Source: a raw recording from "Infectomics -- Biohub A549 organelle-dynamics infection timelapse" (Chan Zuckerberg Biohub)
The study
Live A549 human lung adenocarcinoma cells carrying fluorescent reporters are filmed over time on Mantis, a combined label-free and light-sheet microscope. With this marker the archive has uninfected control fields (9, well A2) and Zika virus fields at MOI 5 (45, five wells).

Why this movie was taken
It is one of the uninfected control fields, with no virus or vehicle added, for comparison with the Zika wells. Left panel: fluorescence, green = SEC61B (endoplasmic reticulum), magenta = pAL17 (viral infection reporter). From general knowledge, not the record, flavivirus sensors of this kind are anchored in the ER and move into the nucleus once the viral protease cuts them. Right panel: label-free phase of the same field, one plane. 57 frames, 30 min apart, 5 to 33 h after the other wells were infected (taking the archive's 'hours post perturbation' as the first frame); 0.260 µm per pixel. Nine frames are empty and shown black. Fluorescence is a projection that may not span the whole cell depth, with gamma 0.7, fixed contrast and possible saturation; bleaching, drift and focus are uncorrected. Fields of one well may overlap. The field was not chosen for what it shows and may be uneventful.

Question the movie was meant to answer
Without virus, how do the ER marker, the reporter's brightness and location, and cell shape and number behave over time?

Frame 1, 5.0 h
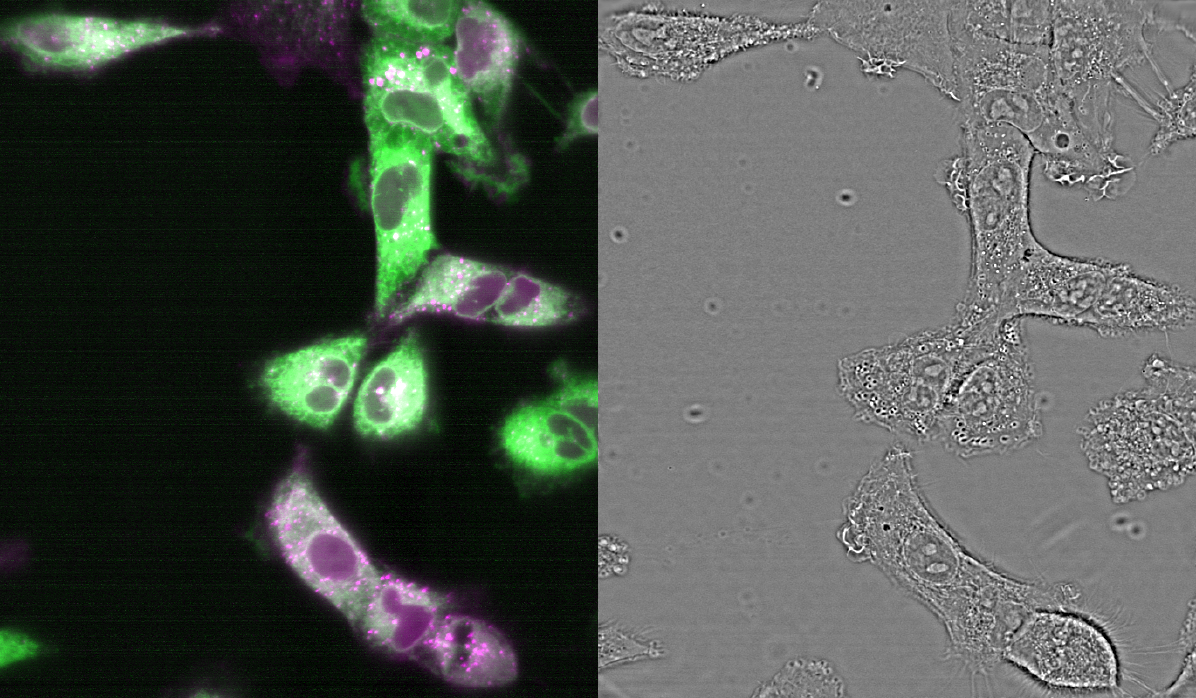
These are A549 cells, a lung adenocarcinoma line derived from alveolar epithelium, growing sparsely with no virus added. SEC61B, a tail-anchored subunit of the translocon that feeds new proteins into the ER, marks that membrane: it fills the cytoplasm with a dense network, finer at the edges, and rings each nucleus because the nuclear envelope is continuous with the ER. Zika replicates on remodelled ER, and its protease would be expected to release pAL17 into the nucleus, so these cells set the baseline for both readouts.

The ER now looks intact, and the cells are spread and attached, some elongated and touching neighbours, others with ruffled margins. Expression varies widely: some cells are rich in SEC61B, others relatively rich in reporter. The reporter shares the cytoplasm with the ER but also sits in bright puncta, perhaps lysosomes or aggregates. Several reporter-rich cells already carry diffuse nuclear signal; without virus, this could be leaky cleavage, incomplete anchoring or out-of-focus light, so nuclear signal alone cannot mean infection. Several cells contain two nuclei or one lobed nucleus, probably from failed or recent divisions. The lowest cell has rounded up on thin retraction fibres, with irregular reporter-free patches and no clear nuclear outline, so it is probably in mitosis.

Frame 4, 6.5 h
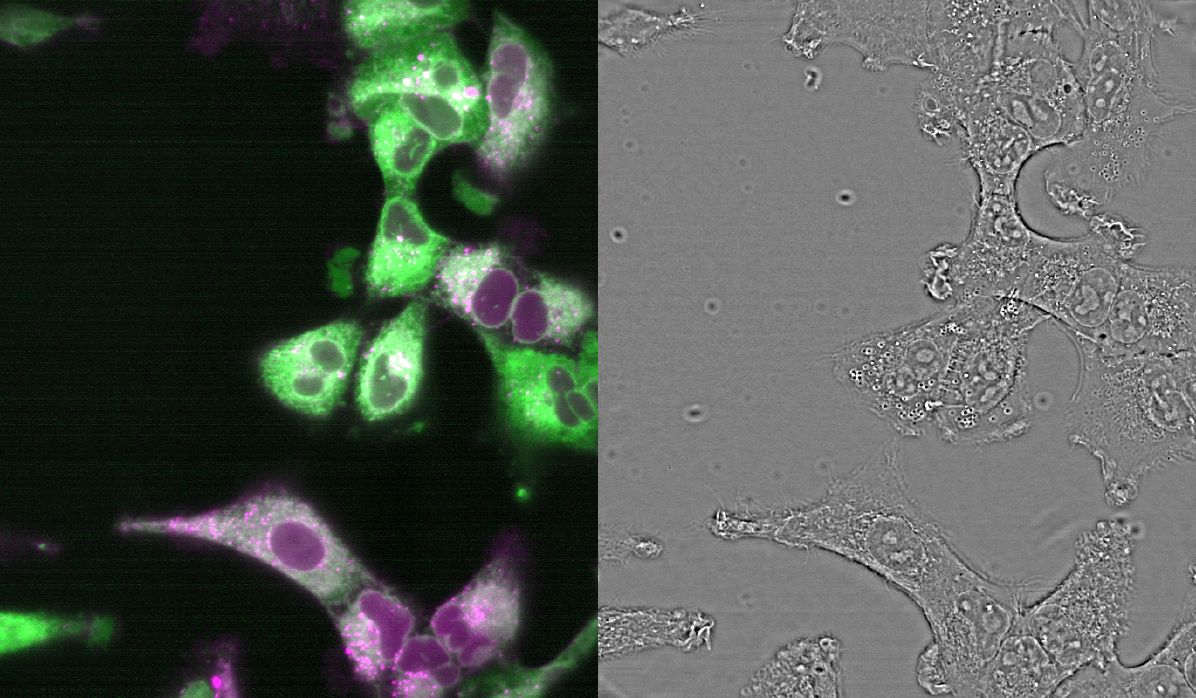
Two cells divide in this interval, so the uninfected population is cycling normally. The SEC61B-rich cell in the upper column loses its nuclear outline by 5.5 h, leaving a small ER-free patch probably filled by condensed chromosomes. By 6.0 h a cleft separates two daughters, and by 6.5 h each has an ER-ringed nucleus and is spreading, with a narrow neck of contact still between them. The ER is thus shared out and re-wraps the chromatin within about an hour, as known from other mammalian cells.

The rounded lowest cell was indeed mitotic: it has split by 5.5 h, and its apparent daughters spread with reporter-filled, lobed nuclei by 6.0 h. That refilling suggests some reporter is soluble and importable without virus, perhaps mixed in while the envelope was open, although out-of-focus light could contribute.

Elsewhere, the cells migrate: the reporter-rich cell beside this pair sends out a long, thin protrusion, and a SEC61B-rich cell with several nuclear lobes moves into contact with the central group.

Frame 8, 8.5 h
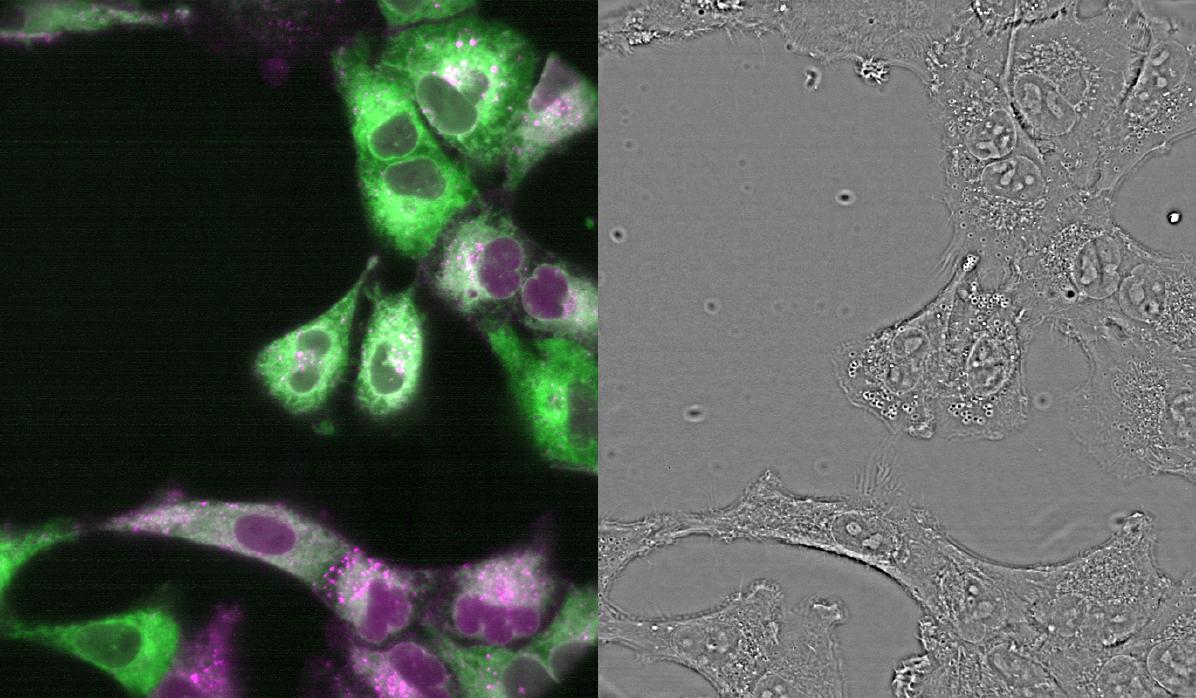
The newly divided daughters in the upper column draw back together instead of crawling apart. Their narrow neck widens by 7.5 h, and by 8.5 h their nuclei lie almost side by side, each ringed by ER, with no clear gap in SEC61B between them. The daughters may be overlapping as they re-spread, or cytokinesis may have regressed into one binucleate cell; without a membrane marker I cannot tell. Both nuclei enlarge, as expected when chromatin decondenses and nuclear import resumes.

Neighbouring cells also close the gap beside this pair: it is encircled by 7.0 h and gone by 8.5 h, probably through advancing lamellipodia. One of the two vesicle-rich cells narrows toward its former contact, leaving a thin tail, while a SEC61B-rich cell crawls in below the elongated reporter-rich cell and spreads.

The reporter-rich central nuclei become more lobed and hold nearly steady signal, while SEC61B-rich nuclei stay dim. The elongated lower cell's nucleus, the brightest, loses about a fifth of its reporter between 6.5 and 8.0 h, and its cytoplasm dims alongside. Nuclear reporter thus differs from cell to cell here and is not building up; bleaching, turnover or dilution could cause the loss.

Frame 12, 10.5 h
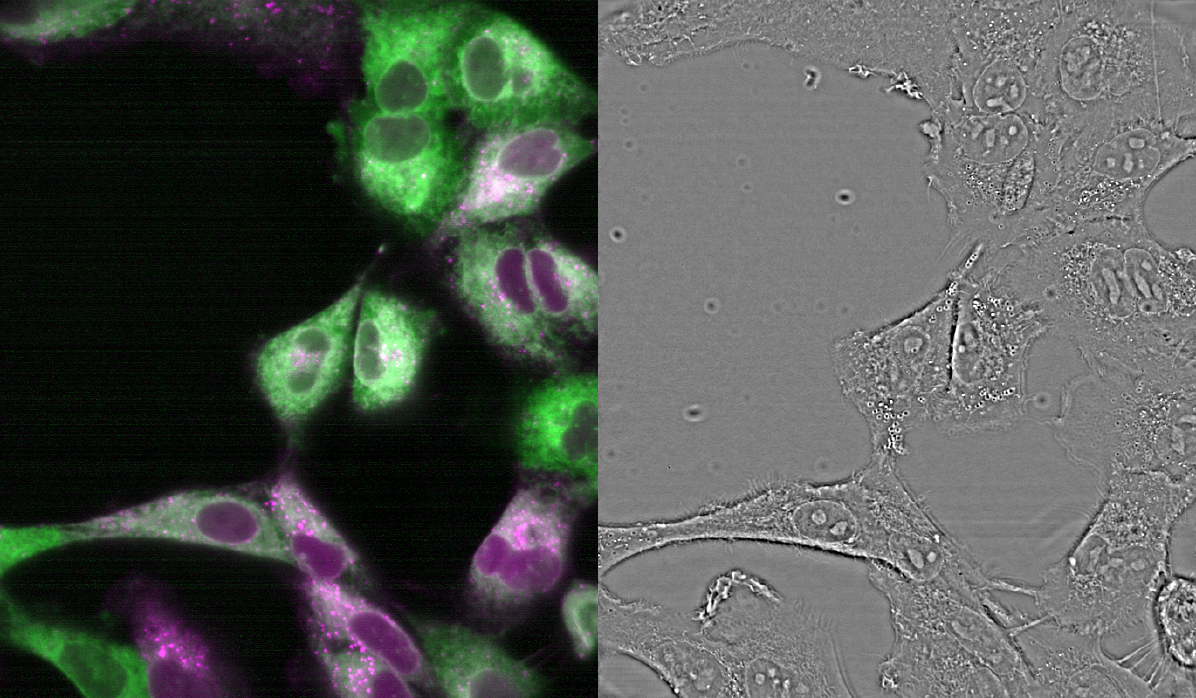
The cells keep migrating and remodelling their contacts, and their nuclei change shape with them. The central reporter-rich nuclei lose most of their deep lobes and end as smooth, parallel ovals pressed together, with SEC61B around both and no visible border between them; one binucleate cell and two tightly apposed cells both fit. Several nuclei in the lower group also lengthen as their cells are drawn out. Much of the lobing is therefore reversible, probably reflecting changing cytoskeletal forces.

One vesicle-rich cell extends a narrow process by 9.5 h that meets a reporter-rich process from the lower group, while the multilobed reporter-rich cell pulls away from that group, leaving thin strands behind. At the lower edge beside it, a cell that still had a large nucleus at 10.0 h is rounded on retraction fibres at 10.5 h, probably entering mitosis.

The upper daughters' nuclei stay adjacent, but at 9.5 h phase shows a dark cell border running up to the point where they meet. They are more likely two overlapping cells than one cell after failed cytokinesis. Nuclear reporter still differs between cells and is falling, by about a fifth in the central nucleus since 8.5 h.

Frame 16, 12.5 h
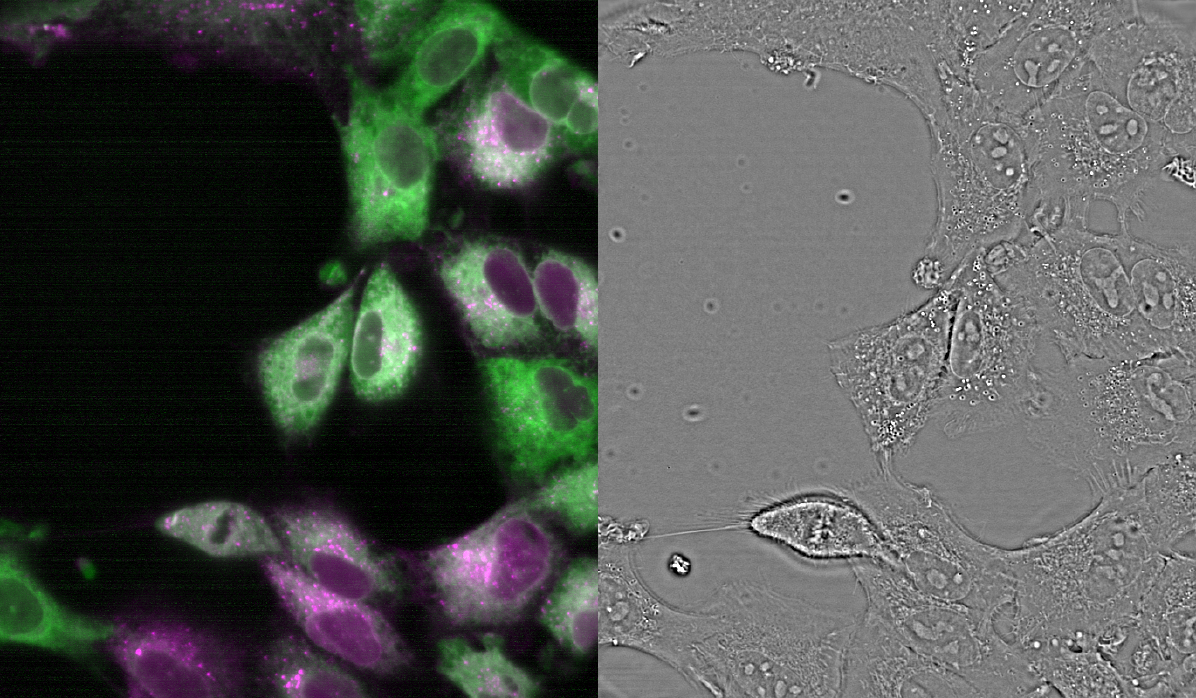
The elongated cell in the lower group enters mitosis, showing how quickly the nuclear reporter pool can be released without virus. It is still spread, with a reporter-filled nucleus, at 12.0 h. By 12.5 h it has contracted onto a retraction fibre, and a dark band free of ER and reporter, probably a metaphase plate, replaces that nucleus. The reporter has apparently mixed into the cytoplasm after envelope breakdown, supporting a soluble nuclear fraction. The cell that rounded at 10.5 h has flattened around an ER-ringed nucleus by 11.0 h, with a second small body beside it, so it probably divided. Another at the lower edge contracts onto fibres at 12.0 h and blebs at 12.5 h, perhaps also dividing.

The upper daughters move apart, one nucleus shifting upward and lengthening while the ER between them narrows. Cytokinesis had succeeded.

In the central reporter-rich pair, one nucleus pinches into two connected lobes at 11.5 h and is a single oval again by 12.5 h, so lobing can reverse within about an hour. The multilobed reporter-rich cell re-spreads and rejoins the lower group by 12.0 h, its nucleus becoming rounder. Before dividing, the elongated cell's nucleus had lost half its reporter since 5.0 h, and the central nucleus fades too.

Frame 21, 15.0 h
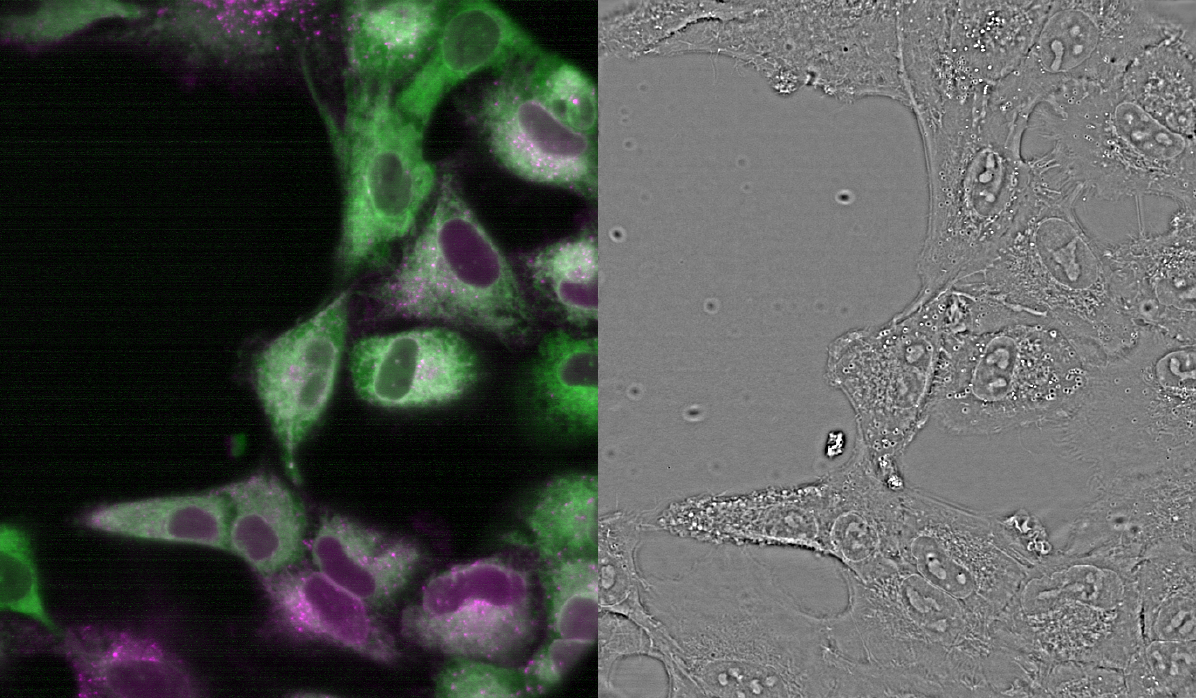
Two more cells divide. The lower mitotic cell's daughters quickly reload their nuclei with reporter: by 13.0 h two bodies joined by a narrow waist replace the metaphase cell, each with a small, ER-bounded nucleus already containing reporter. By 15.0 h these nuclei have enlarged and smoothed while the daughters flatten, one still elongated. Recovery this fast fits re-import of the soluble pool released at envelope breakdown, probably through newly assembled pores, rather than fresh cleavage. Division alone can therefore empty and refill a nucleus without virus.

The SEC61B-rich cell with a large and a small nucleus, beside the upper punctate cell, rounds at 14.5 h around an ER-free chromosome patch and is flat again by 15.0 h with a lobed, ER-lined nucleus. An extra nucleus did not prevent mitosis.

The central reporter-rich nuclei separate with their own cytoplasm, a gap opening by 13.5 h, so they belong to two cells. One of these spreads into a triangle toward the vesicle-rich pair. Within that pair, one cell withdraws its pointed end by 14.5 h and its body reorients, while its partner lengthens a tail toward the new daughters.

The multilobed nucleus becomes broad and elongated. Reporter in established nuclei does not rise; the triangular cell's continues to fade.

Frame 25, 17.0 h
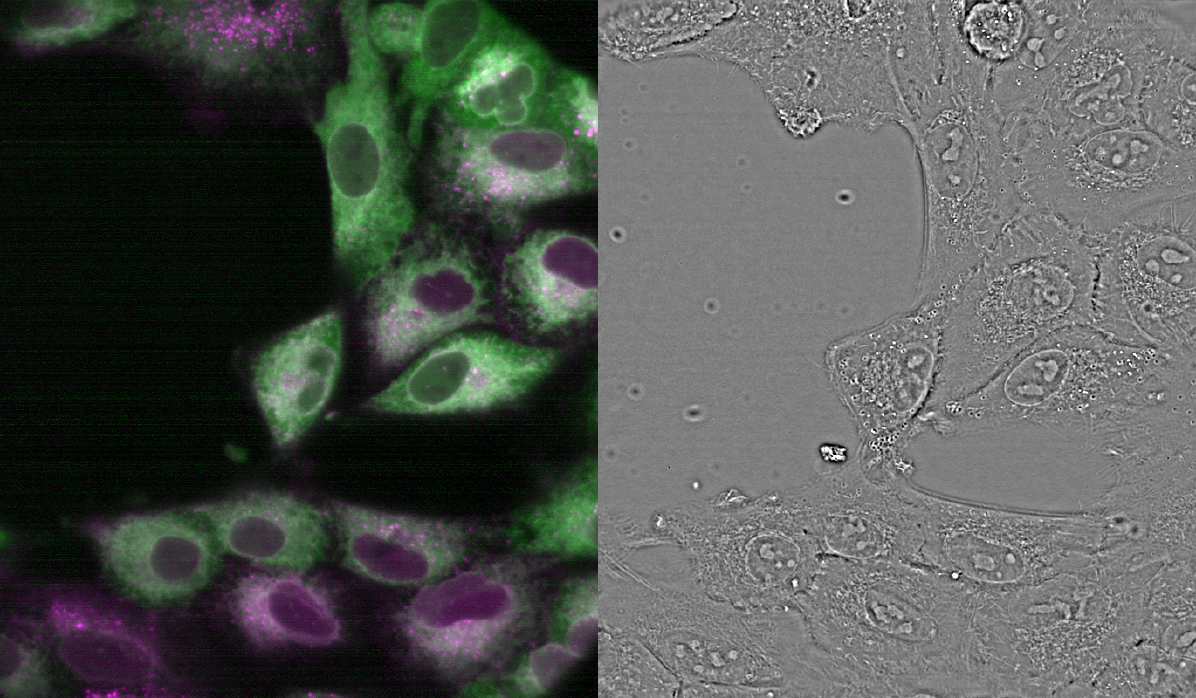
The cells keep spreading and adjusting their contacts, and the recent lower daughters complete their return to a flat interphase shape. The elongated daughter withdraws its pointed end by 15.5 h and spreads broadly. The opening beneath it shrinks and nearly closes by about 16.5 h, probably through advancing lamellipodia from the surrounding cells. Both daughters keep rounded, ER-ringed nuclei, but their nuclear reporter falls by about 40% between 13.0 and 16.0 h, faster than in the neighbouring triangular cell. The pool reloaded after division is therefore not held constant; dilution into enlarging nuclei could add to bleaching or turnover.

The central triangular cell shortens, and its smooth oval nucleus becomes compact, notched and creased by 17.0 h. Lower cell tension could let the envelope fold, although nuclear rotation could contribute. The SEC61B-rich cell that divided at 14.5 h also has a deeply lobed nucleus. The SEC61B-rich column cell shows the opposite change, its nucleus becoming broader and smoother, while the right-hand vesicle-rich cell draws out into a spindle.

At the top edge, a vesicle-rich cell narrows by 16.5 h and is a ball on a retraction fibre at 17.0 h, with ER throughout and no ringed nucleus, so it is probably in mitosis. Established nuclei show no reporter rise.

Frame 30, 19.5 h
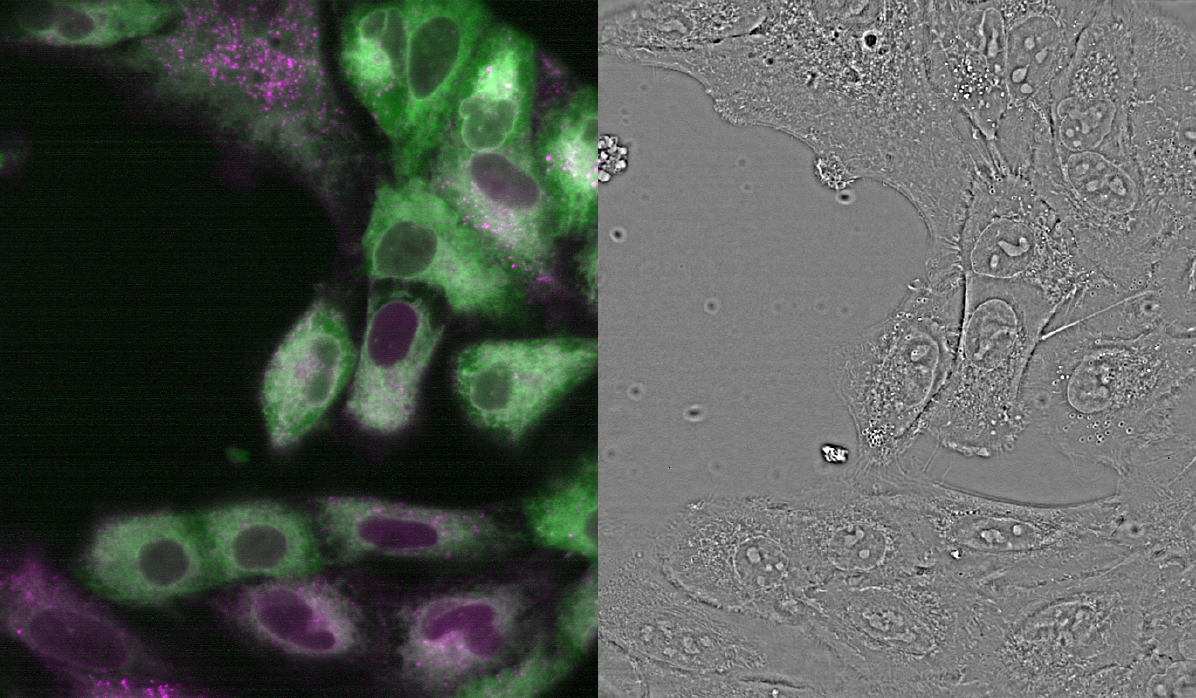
The central cells rearrange as the triangular cell pushes between the two vesicle-rich cells. It draws out downward, and its notched nucleus becomes a smooth oval by about 18.5 h. Re-smoothing during elongation fits my suggestion that low tension had let the envelope fold, although rotation could contribute. Its reporter-rich former partner moves away, and a straight strand at 19.0 to 19.5 h is probably a retraction fibre left by separating cells.

The SEC61B-rich column cell retracts its long upper end and crawls down against the triangular cell, while the puncta-rich cell above spreads a broad lamella into the vacated space. The right-hand vesicle-rich cell loses its spindle shape by 18.0 h, then extends the opposite way.

The rounded top cell re-spreads by 17.5 h with its vesicles and two small ER-ringed compartments pressed together, where no nuclear outline was visible at 17.0 h. That is mitotic exit rather than death. The compartments could be one deeply cleft nucleus or two nuclei; a sister may lie outside the field. They stay cleft through 19.5 h.

Two lower reporter-rich nuclei become deeply indented. Nuclear reporter shows no general rise: by 18.5 h the triangular cell's nucleus holds less than half its 5.5 h signal.

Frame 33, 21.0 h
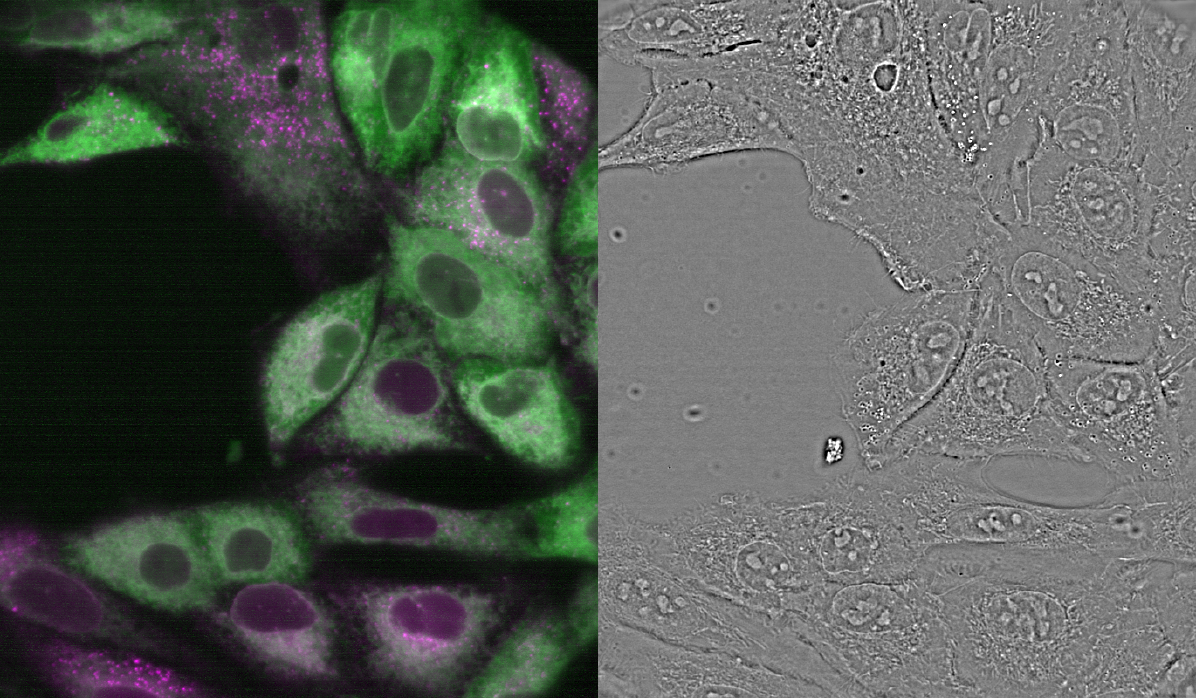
The central cells now pack into a continuous sheet as they migrate. The SEC61B-rich column cell spreads downward and sideways, its nucleus indenting at 20.0 h and returning to a smooth oval by 20.5 h. The triangular cell shortens and broadens under it, while the right-hand vesicle-rich cell joins them, retracts its long end by 21.0 h and acquires a notched nucleus. The two deeply indented lower reporter-rich nuclei also become broader and smoother, so these folds too are reversible, probably reflecting changing cytoskeletal load.

The puncta-rich upper cell advances its lamella along the open space until it meets the left vesicle-rich cell. Within it, a vacuole that excludes both ER and reporter enlarges, possibly a macropinosome or swollen endosome. Such a vacuole without virus warns against reading isolated vacuoles as Zika damage. A SEC61B-rich cell also crawls in from outside the field at 20.0 h and spreads against its neighbours, so cell number here changes through migration as well as division. Nuclear reporter shows no general rise.

